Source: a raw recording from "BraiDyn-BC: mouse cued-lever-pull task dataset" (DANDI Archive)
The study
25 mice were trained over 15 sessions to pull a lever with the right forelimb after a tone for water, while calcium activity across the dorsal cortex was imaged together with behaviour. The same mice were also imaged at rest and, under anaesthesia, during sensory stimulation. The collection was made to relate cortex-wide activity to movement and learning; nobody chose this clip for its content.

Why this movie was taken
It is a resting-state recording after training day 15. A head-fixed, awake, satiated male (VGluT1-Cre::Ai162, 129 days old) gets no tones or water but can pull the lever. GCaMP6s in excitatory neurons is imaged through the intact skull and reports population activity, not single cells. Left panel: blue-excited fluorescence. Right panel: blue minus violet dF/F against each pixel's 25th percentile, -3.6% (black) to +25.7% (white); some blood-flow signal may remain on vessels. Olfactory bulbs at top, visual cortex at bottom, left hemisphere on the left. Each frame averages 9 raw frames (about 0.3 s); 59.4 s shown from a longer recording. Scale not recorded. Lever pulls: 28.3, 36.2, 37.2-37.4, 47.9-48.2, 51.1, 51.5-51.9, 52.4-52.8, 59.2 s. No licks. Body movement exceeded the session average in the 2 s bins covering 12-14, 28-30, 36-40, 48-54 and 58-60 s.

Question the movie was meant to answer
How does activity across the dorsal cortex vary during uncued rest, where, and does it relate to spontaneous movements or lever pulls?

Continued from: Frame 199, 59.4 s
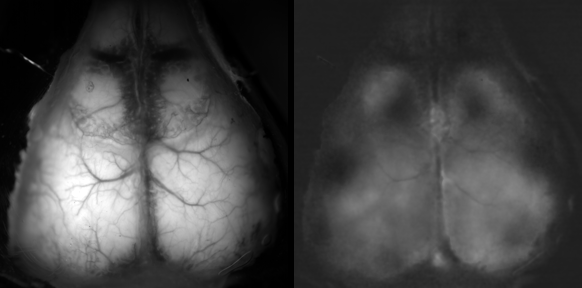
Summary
Excitatory neurons of this resting cortex moved repeatedly between a few bilateral activity states, probably coupled by callosal, thalamic and arousal-related input. In one state, frontolateral motor cortex and the anterior lateral somatosensory strip fired together (near 0.6, 2.7, 5.1, 20.7-21.9, 24.0, 32.7-34.2, 41.7-44.7, 56.1 and 57.3 s). Bursts lasted from under a second to about 3 s, at irregular intervals, and could recur within about 1 s. In another, posterior cortex activated broadly and often sharpened into mirrored limb-trunk to posterolateral somatosensory bands while frontolateral cortex fell to or below baseline (12.6-12.9, 28.8, 36.6-38.1, 48.3-48.6 and 51.3-52.8 s). As the bands faded, low signal usually shifted from frontal to lateral somatosensory cortex and frontal cores recovered (15.3, 30.6, 50.1 and 55.8 s). Inhibition, adaptation or withdrawn drive could explain this order, with delayed blood flow perhaps deepening the dips. The two ends were not strictly exclusive: they were active together at 17.1, 22.8, 28.2, 35.4, 47.7 and 59.1 s, and around most pulls the front fell only as the posterior state built. At 59.4 s posterior cortex was broadly active and the motor cores were dimming.

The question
Partly answered. Uncued activity varied greatly, mainly in frontolateral motor, somatosensory and posterior visual-retrosplenial cortex. Across the 2 s bins, movement went with more limb-trunk and posterolateral activity (rank correlation 0.66) and less frontolateral activity (-0.57). Strong posterior states accompanied the logged pulls (28.8, 37.8, 48.3, 52.8 s; still developing at 59.4 s) and one movement bin without a pull (12.3 s). They are not specific to pulling, and a weaker version appeared without above-average movement at 17.7 s. Frontolateral bursts mostly occurred without pulls or above-average movement (2.7, 24.0, 42.9 s), so they look internally generated. The same mouse made many such bursts on training day 3 in a clip with no licks, pulls or above-average movement. In a day 12 task clip, lick periods raised this region to 10% at most, against 24% here, so licking-like movement alone is an unlikely cause. In that task clip frontolateral activity rose with movement, so its suppression here is not a fixed companion of movement. Posterior cortex rose before the 36.2 s pull (from 35.4 s) and a few tenths of a second before the 51.1 s pull, so pull feedback alone cannot explain it. In other mice, cortex-wide activity predicts self-initiated pulls seconds ahead, limb somatosensory cortex generally best [PMC9671502]. The 2 s movement bins, slow GCaMP6s and a single short clip leave cause and order unresolved.

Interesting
1. Frontolateral bursts are near-identical on the two sides and can gain 15 to 25% within 0.3 s; core and margins then decay at the same rate, so the core outlasts the rest only because it is driven hardest. They may be normal spontaneous network events, and graded sizes and the 3 s episode favour this. But some GCaMP6 mouse lines show interictal-like events above 10% that favour anterolateral cortex and are nearly always bilateral [PMC5604087], and 0.3 s frames with GCaMP6s cannot exclude them. Similar fast bursts appear in two other resting mice of this genotype. Field-potential recording, faster imaging, mice with another sensor, and face video would separate the options.

2. Somatosensory bands were often broader or stronger on the right, ipsilateral to the pulling limb, although a compact left limb-trunk focus was equally intense at 52.2-52.8 s. Right visual cortex was also nearly twice the left then. Posture or left-limb and whisker movement could contribute. Uneven illumination or bone clarity is less likely, because in the day 12 task clip left limb-trunk cortex exceeded the right during a pull and lick bout. Confidence is moderate. Limb tracking, left-forelimb pulling and mapping each limb's response in the same mouse would separate these.

3. The olfactory bulbs dipped as several posterior states built and brightened as they faded (15-17, 38.7-42.6, 55.8-57.3 s), trailing posterior cortex by about 3.6 s. Sniffing after movement is possible, but the uncorrected bulb signal swings further than the corrected one, unlike in cortex, which points to blood flow or motion (damping of dim pixels could add to this), and the other clips do not show such a strong lag. Confidence in a neuronal cause is low. Recording breathing, briefly blocking airflow and checking the violet channel would test it.

